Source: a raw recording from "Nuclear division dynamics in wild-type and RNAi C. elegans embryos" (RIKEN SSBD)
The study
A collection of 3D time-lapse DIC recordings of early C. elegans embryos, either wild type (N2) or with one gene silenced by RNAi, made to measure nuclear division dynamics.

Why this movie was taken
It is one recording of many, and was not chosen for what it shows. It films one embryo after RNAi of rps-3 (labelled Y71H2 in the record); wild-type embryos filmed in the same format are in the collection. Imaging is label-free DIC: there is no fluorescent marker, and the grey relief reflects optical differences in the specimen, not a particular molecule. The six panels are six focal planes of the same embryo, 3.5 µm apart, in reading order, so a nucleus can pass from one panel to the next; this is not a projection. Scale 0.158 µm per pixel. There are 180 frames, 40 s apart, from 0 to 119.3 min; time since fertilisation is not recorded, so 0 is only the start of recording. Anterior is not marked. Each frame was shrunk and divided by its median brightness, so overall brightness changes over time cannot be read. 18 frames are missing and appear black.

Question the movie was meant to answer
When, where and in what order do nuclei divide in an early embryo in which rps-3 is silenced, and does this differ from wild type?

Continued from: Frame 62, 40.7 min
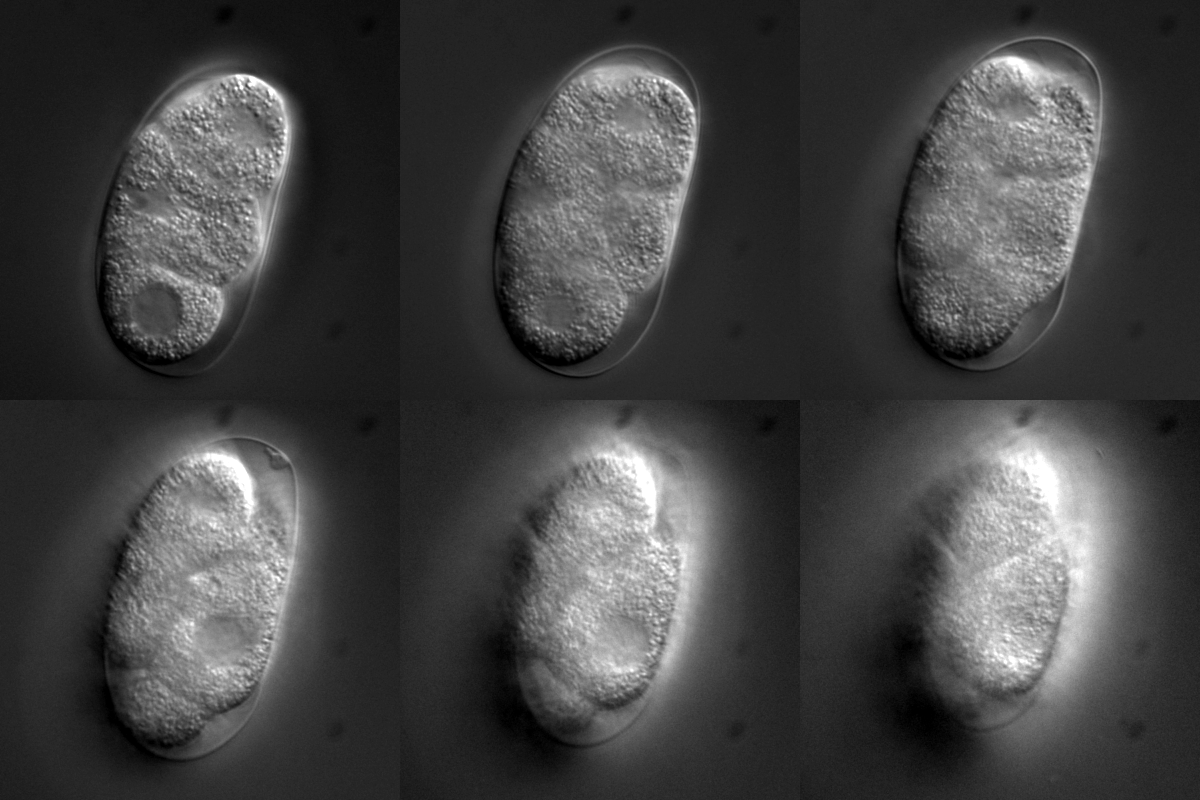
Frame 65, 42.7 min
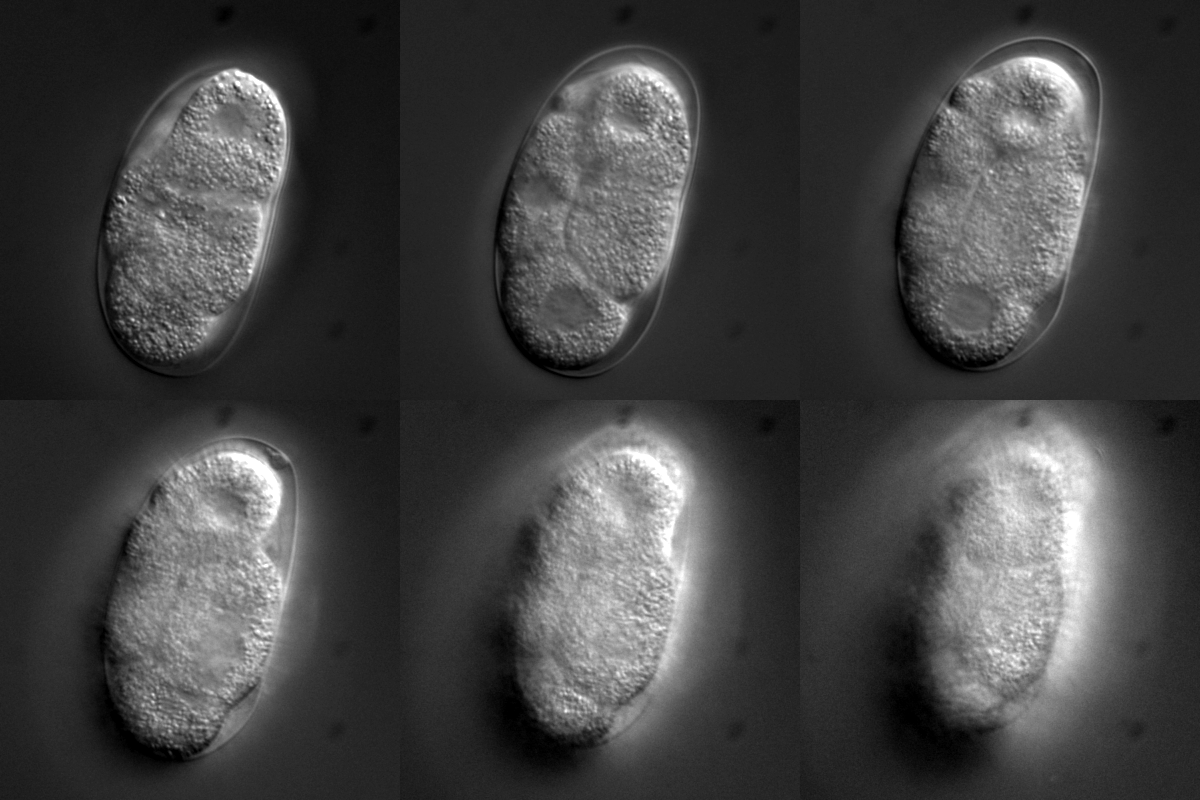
EMS enters mitosis while P2 remains in interphase or prophase, so the embryo keeps the wild-type order: AB daughters, then EMS, then P2. EMS's nuclear disc is already blurred at 41.3 min and is lost as a sharp outline by 42.0 min, consistent with envelope breakdown about 3–4 min after the AB cells. This argues against a gross EMS delay after rps-3 RNAi; no EMS furrow is visible yet.

The AB clefts deepen into long curved boundaries, so ABa and ABp have probably finished cleaving, making a six-cell embryo. An anterior daughter shows a clear, granule-free nucleus, consistent with envelope reassembly.

The cells also shift inside the shell: a gap opens beside the anterior cells in the near planes while the deeper anterior gap narrows, and P2's intact nucleus moves about 3.5–7 µm deeper. In wild type, chiral cortical actomyosin flows skew the AB daughters at this stage; that may contribute here, but rolling of the embryo could also explain it, and handedness cannot be judged.

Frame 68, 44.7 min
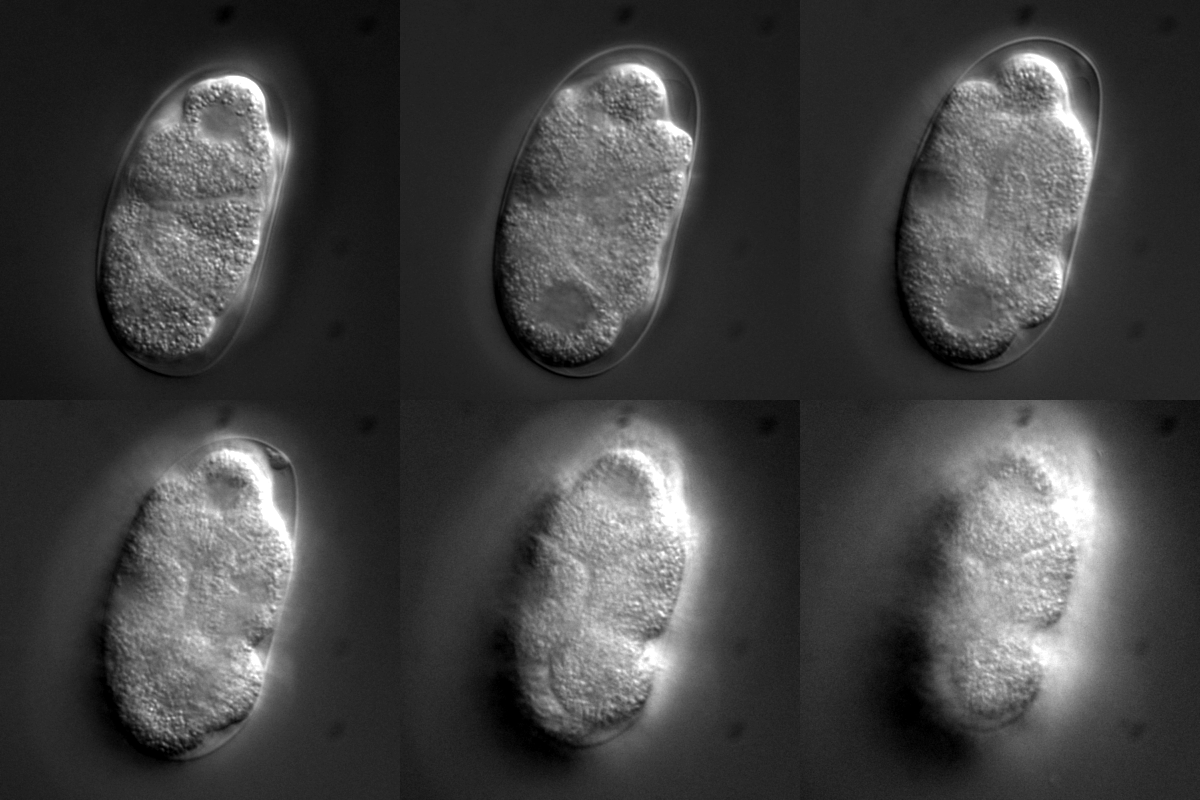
EMS is now cleaving into a future anterior MS and posterior E, while P2 still holds back. By 44.0 min EMS bulges posteriorly alongside P2, consistent with anaphase elongation. By 44.7 min a deep furrow cuts its outer side in the two deepest planes, rounding off a future E beneath P2, though granules still bridge the halves, so cytokinesis is probably unfinished.

This furrow comes within about 3 min of envelope breakdown and about 4 min after the AB clefts, so EMS mitosis runs at a near-normal pace after rps-3 RNAi. The anteroposterior cleavage implies a spindle aligned with that axis. In wild type, Wnt and Src signalling from P2 helps orient it, but normal orientation alone does not prove that MS and E will adopt different fates.

Anterior nuclei in near and deep planes support completed ABa division, while these daughters round up and indent beside their neighbours. P2's disc remains intact, leaving its delay untested.

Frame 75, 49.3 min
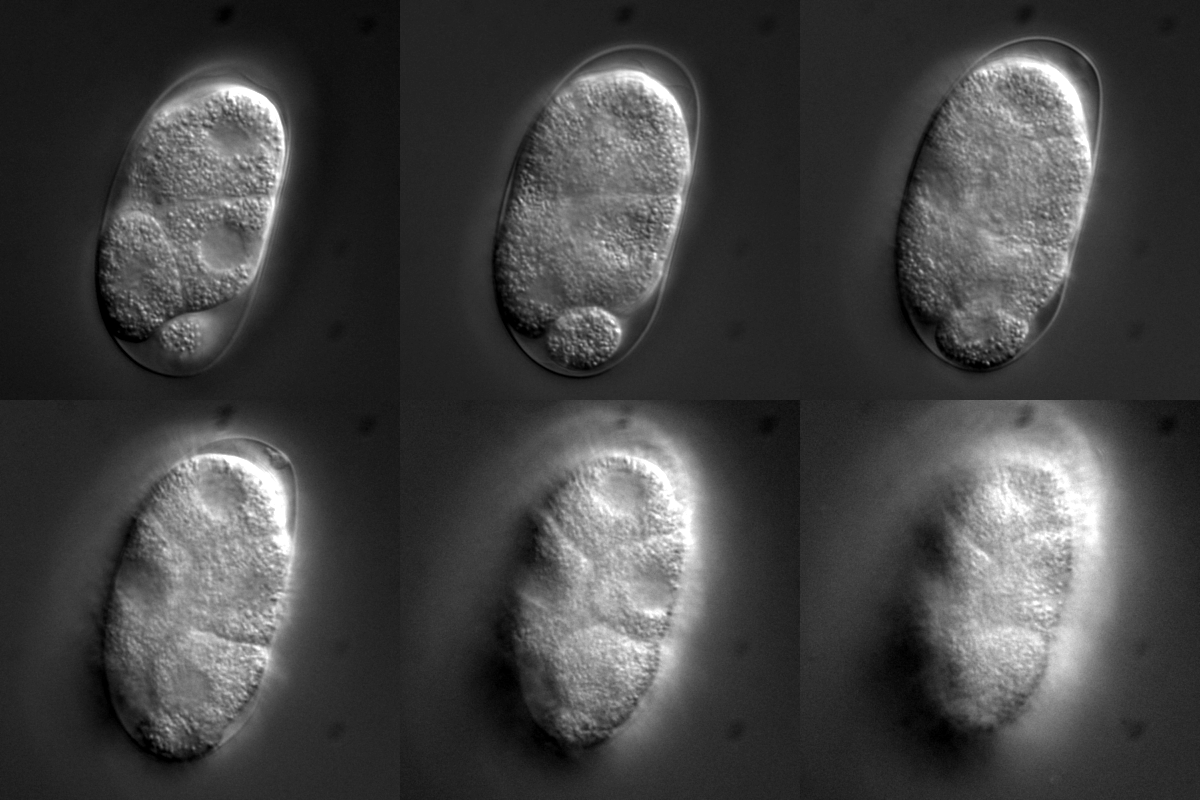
P2 has now divided unequally, into a small posterior cell, probably germline P3, and a larger sister, probably C. This brings the embryo to about eight cells. P2's nuclear outline blurs by 46.0 min, consistent with envelope breakdown. By 47.3 min P2 is lengthened and its clearing is drawn out along the same axis, as expected of a spindle in anaphase. By 48.0 min a neck cuts off a granular bud at the posterior pole, and by 49.3 min the bud is a rounded cell about 10 µm across, apparently separate.

P2 cleaves roughly 3–4 min after EMS, so the wild-type order AB daughters, EMS, P2 holds, with no gross delay after rps-3 RNAi. In wild type, PAR polarity and spindle displacement make P3 smaller; the unequal size fits this, but does not show that germline factors were segregated.

A complete deep boundary separates MS from E by about 46.0 min, and a posterior clearing is probably E's re-forming nucleus. AB descendants hold sharp nuclei in interphase or prophase, while the protruding anterior daughter flattens against its neighbours, probably as mitotic cortical tension falls.

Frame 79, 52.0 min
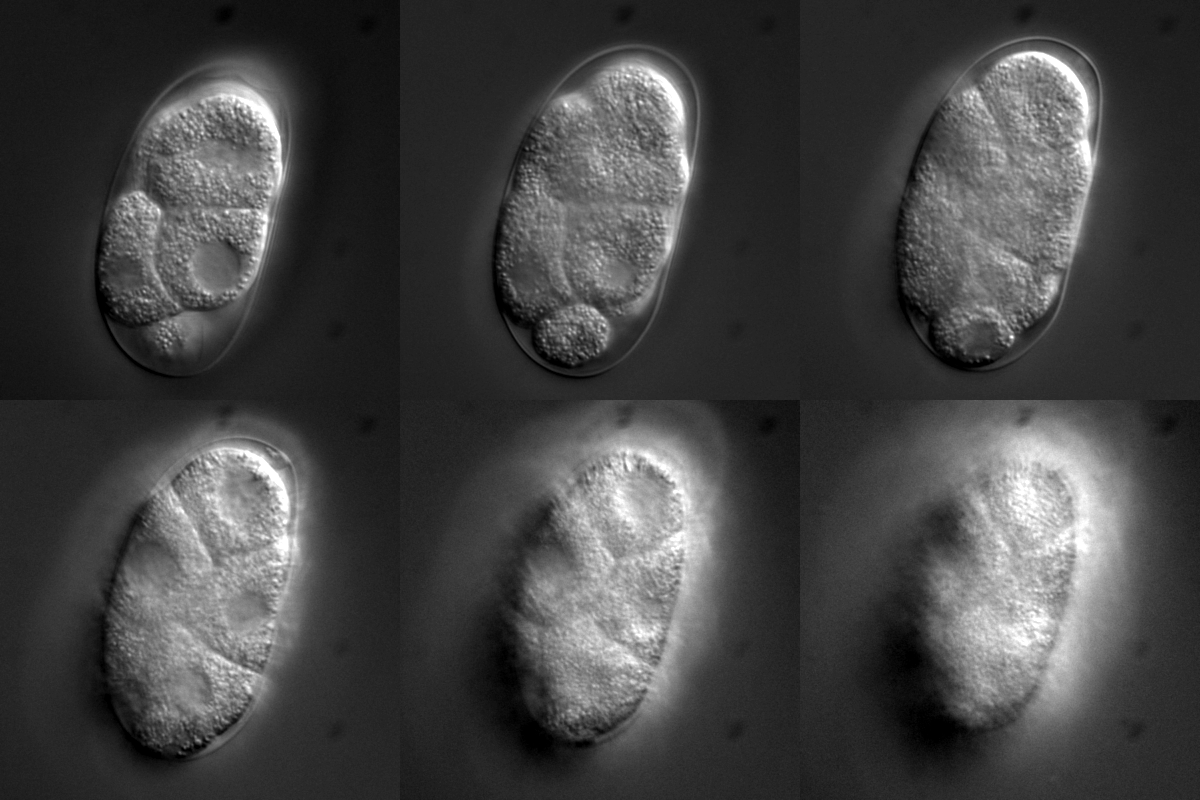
The newly born posterior cells are rebuilding nuclei while the AB lineage approaches its next division. P3 shows a distinct round nucleus by about 50.7 min, and the neighbouring near-side cell, probably C, gains a clearing by 52.0 min. This is consistent with import and chromatin decondensation after P2's division, and supports completed separation of P3. E's nucleus also becomes clearer in the deeper planes.

The AB descendants are further along. The near posterior one, probably an ABp daughter, and the deeper anterior one keep large, sharp nuclei. The near anterior cell's nucleus flattens against the near surface and loses its round outline by 50.7 min, becoming a broad clearing about 10 µm wide. Its envelope may be breaking down, about 10 min after the AB clefts, or the nucleus may simply be deforming as it is tipped out of focus; either way this cycle is not obviously slowed by rps-3 RNAi. That cell rounds away from its neighbours, and a deeper cleft sharpens between anterior cells from 50.7 min; rising cortical tension probably contributes. No new AB cytokinesis is evident, so the embryo remains at about eight cells.

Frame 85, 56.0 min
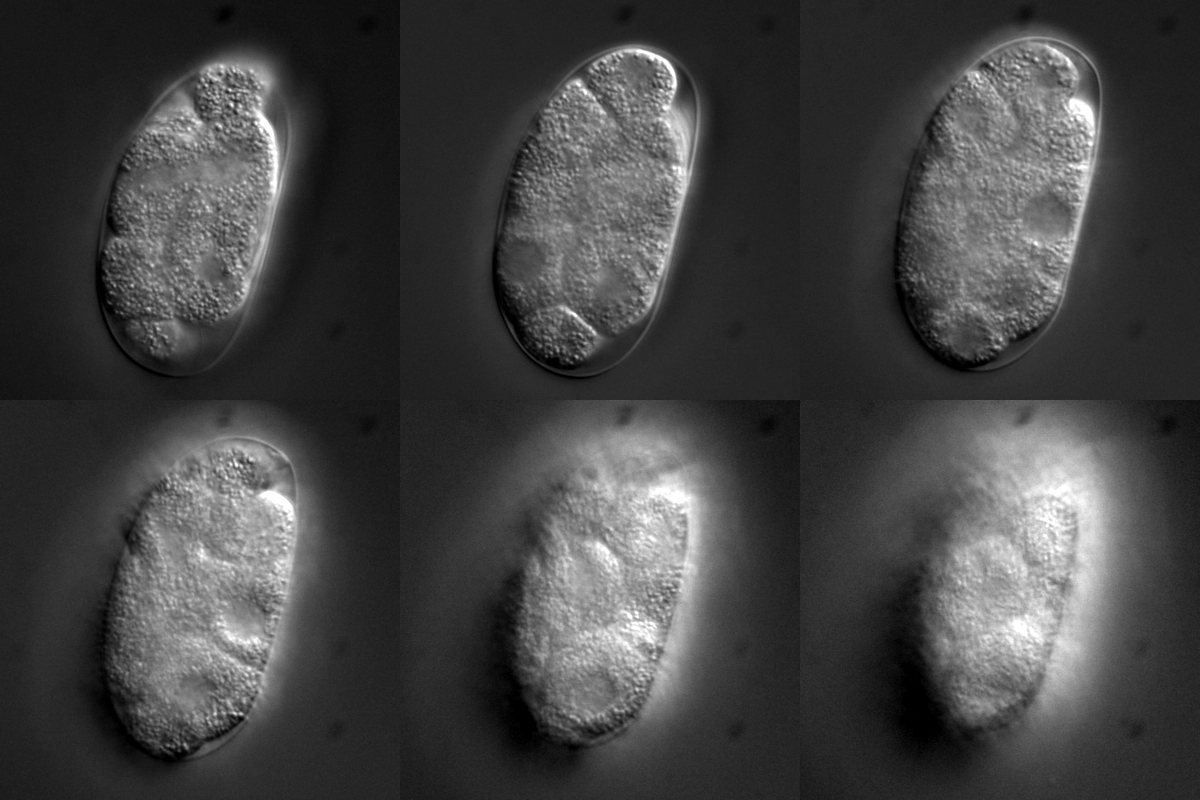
The AB lineage is in its next mitotic round, while MS, E, C and P3 hold back. The near posterior AB cell keeps a sharp nucleus until about 54.0 min, then loses it by 54.7 min, leaving an irregular granule-poor streak along its own length, so its envelope has probably broken down. In its near anterior neighbour the broad clearing narrows from about 54 min and by 56.0 min is a thin transverse band some 20 µm long, as expected of an anaphase spindle. Since other AB cells here take 2–3 min from envelope loss to cleavage, that cell's envelope probably broke down near 53–54 min too, and its earlier blurring was prophase.

The deeper anterior AB cell is apparently cleaving. From 54.7 min a granular lobe rises from it into the nearest plane, and by 56.0 min a neck and deeper notches partly separate it, about 15 min after the previous AB clefts. That is roughly the wild-type interval, so rps-3 RNAi causes no gross delay. Cytokinesis may be incomplete, so twelve cells cannot yet be claimed.

Ventrally, probably in MS, a nucleus enlarges and sharpens, and C's also becomes clearer, consistent with continued nuclear import in interphase. Thus the lineages remain asynchronous, with AB leading.

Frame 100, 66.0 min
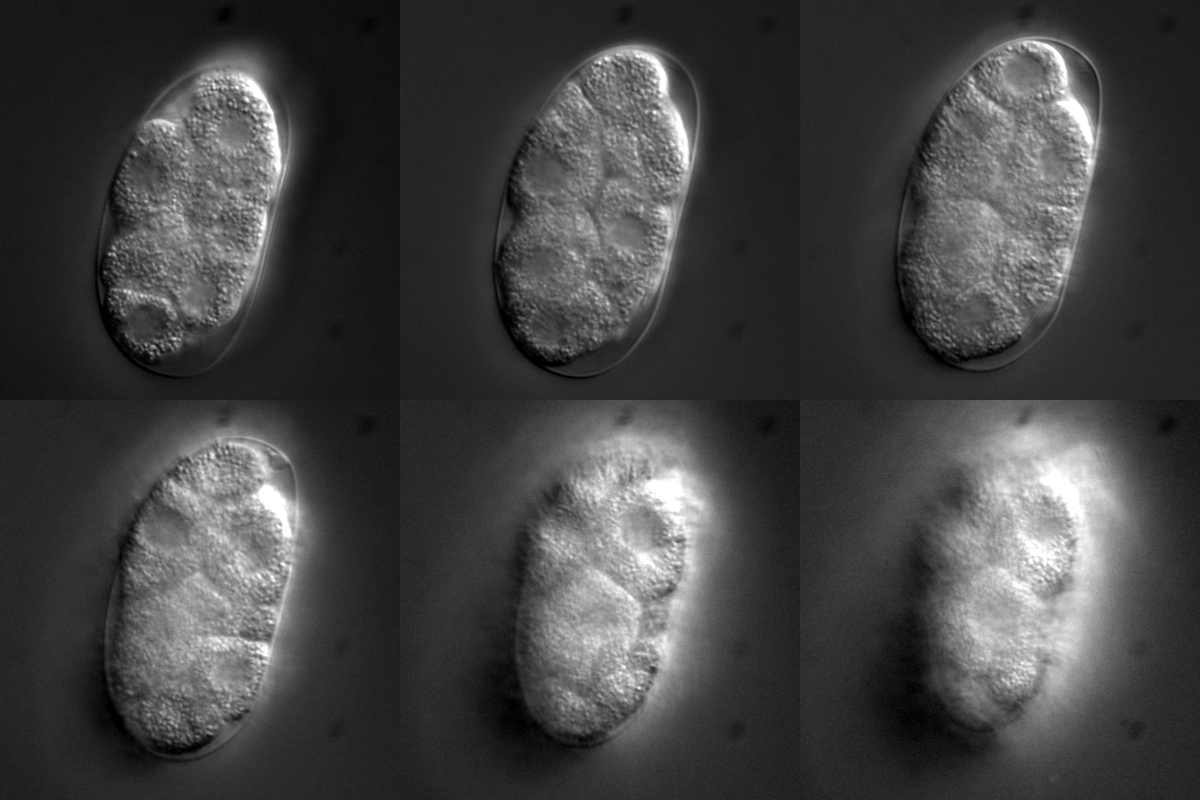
The AB lineage has finished its mitotic round, and the EMS and P2 descendants now follow in turn. The anterior lobe was a real daughter: it holds a nucleus by about 57.3 min and keeps it to 66.0 min, enclosed by its own boundary. From 56.7 to 61.3 min, clefts split the near cells and round nuclei appear on each side, consistent with envelope reassembly. The embryo has probably passed the twelve-cell stage, although I cannot count every cell.

The ventral nucleus assigned to MS swells, blurs from 59.3 min and is gone by 62.0 min, and a cleft cuts that region at 62.0–62.6 min. New nuclei lie on either side of it by 65.3 min, so MS has probably cleaved, 17–18 min after EMS and near the wild-type interval. E follows closely: its nucleus fades at 61.3 min and is lost by 62.0 min, rounded lobes separate by 63.3–64.0 min, and nuclei stand in a ventral and a more posterior cell by 65.3–66.0 min. These are probably Ea and Ep.

A posterior dorsal cell, probably C, enlarges its nucleus through 64.0 min, then loses the outline by 66.0 min, suggesting mitotic entry. P3's nucleus stays intact, as expected for the slow germline cycle. The order MS, E, C, with P3 still waiting, shows no gross rps-3 delay.

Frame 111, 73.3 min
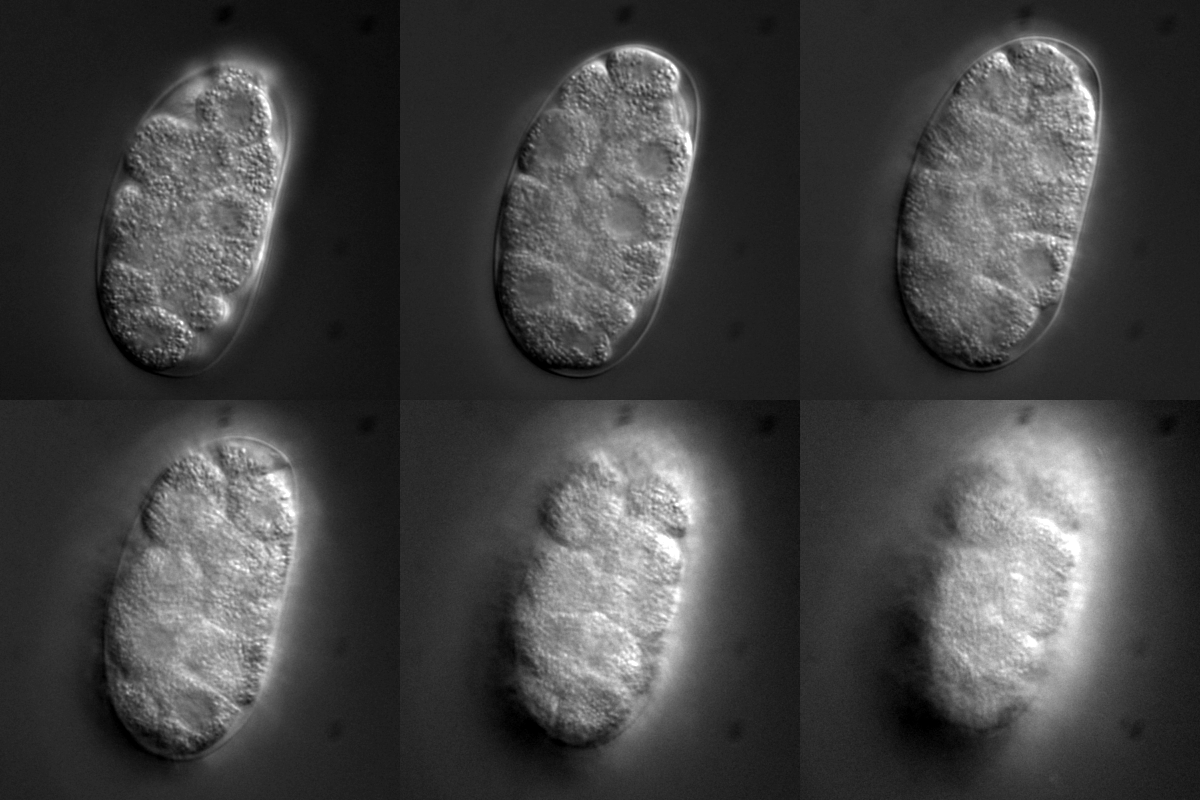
The AB lineage goes through another mitotic round, C has just divided, and P3 is entering mitosis. The near anterior AB cells keep sharp nuclei through about 69.3 min. By 70.6 min at least one outline blurs, and by 73.3 min new clefts cut the anterior cap, where rounded lobes fill the former gap and separate at depth. This suggests envelope breakdown followed by cleavage, roughly 15–17 min after the previous AB round, close to wild type, although missing frames at 71.3–72.0 min hide anaphase. Two ventral mid-embryo cells, probably the MS daughters, keep sharp nuclei throughout, so they are on a different clock.

The posterior cell that lost its nucleus at 66.0 min, probably C, has likely cleaved by 67–68.6 min: its clearing gives way to two smaller near-side nuclei about 8 µm apart, 19–20 min after P2 divided. The deeper posterior nucleus behind an oblique boundary was already present while C was intact, so it is more probably Ep, lying behind Ea.

P3's nucleus stays round to about 70.6 min, then is lost by 72.6 min. By 73.3 min P3 is elongated, with a clearing drawn toward its deeper end, so it is probably dividing, about 25 min after its birth. Asynchrony persists, with no gross delay after rps-3 RNAi.

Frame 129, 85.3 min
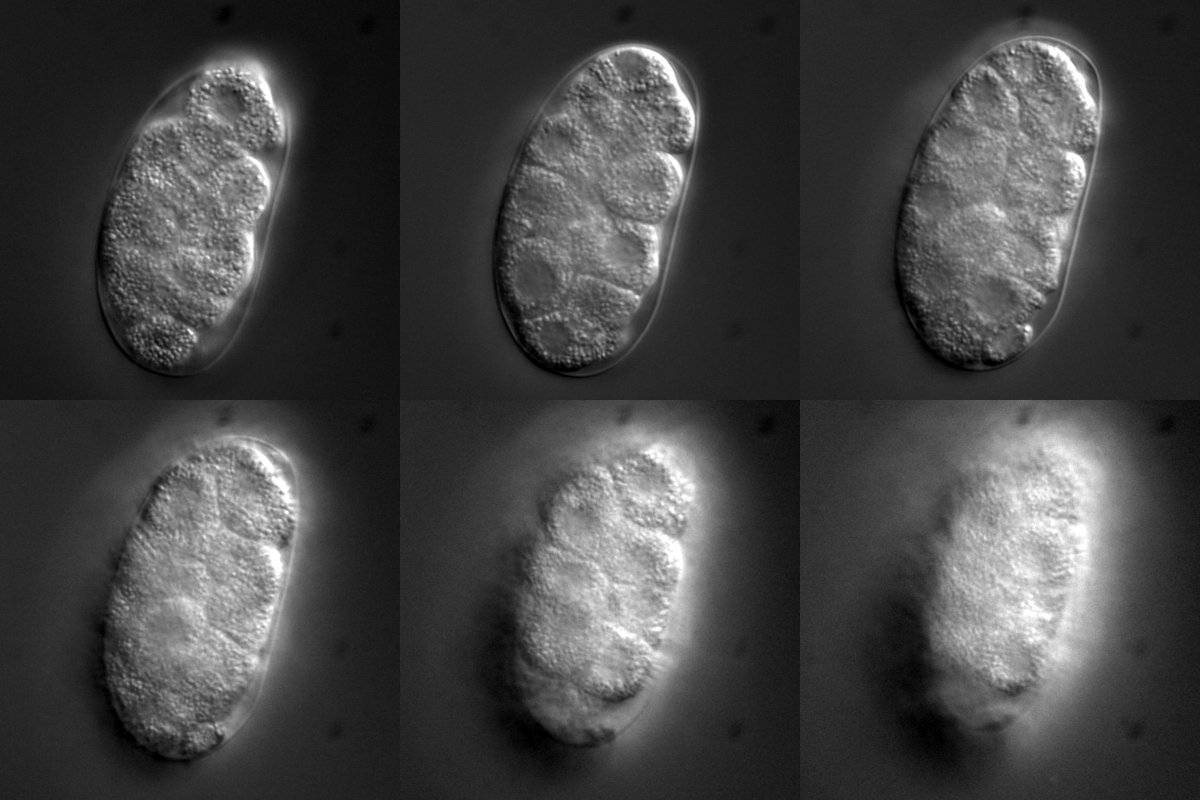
P3 has divided, and the MS daughters have gone through mitosis while the AB lineage rests in interphase. From 74.0 min a notch at the posterior pole pinches a small granular lobe off P3; by 75.3 min it is a separate cell about 6–7 µm across with its own clearing. Its larger near sister shows a nucleus by 74.6–76.0 min. This is about 26 min after P2 cleaved and fits an unequal division into P4 and D; the smaller cell, which settles deeper beside the E daughters, may be P4, but identities are unproven.

Anterior AB nuclei sharpen by 75–77 min, supporting completion of the earlier cleavages, and then stay intact. The two mid-embryo ventral cells behave differently. Their nuclei stayed sharp while AB divided, grew until 81–82 min, and lost their outlines by 84 min; the cells rounded up and deep clefts separated lobes by 84.6–85.3 min. They are therefore probably the MS daughters, dividing about 21–22 min after MS cleaved, although cytokinesis is not proven.

By contrast, a large dorsal posterior nucleus, probably in a C daughter, stays intact. So do the two ventral nuclei of Ea and Ep, Ea's sitting about 8–10 µm beneath the surface, which does not yet show gastrulation. No gross rps-3 delay is evident.

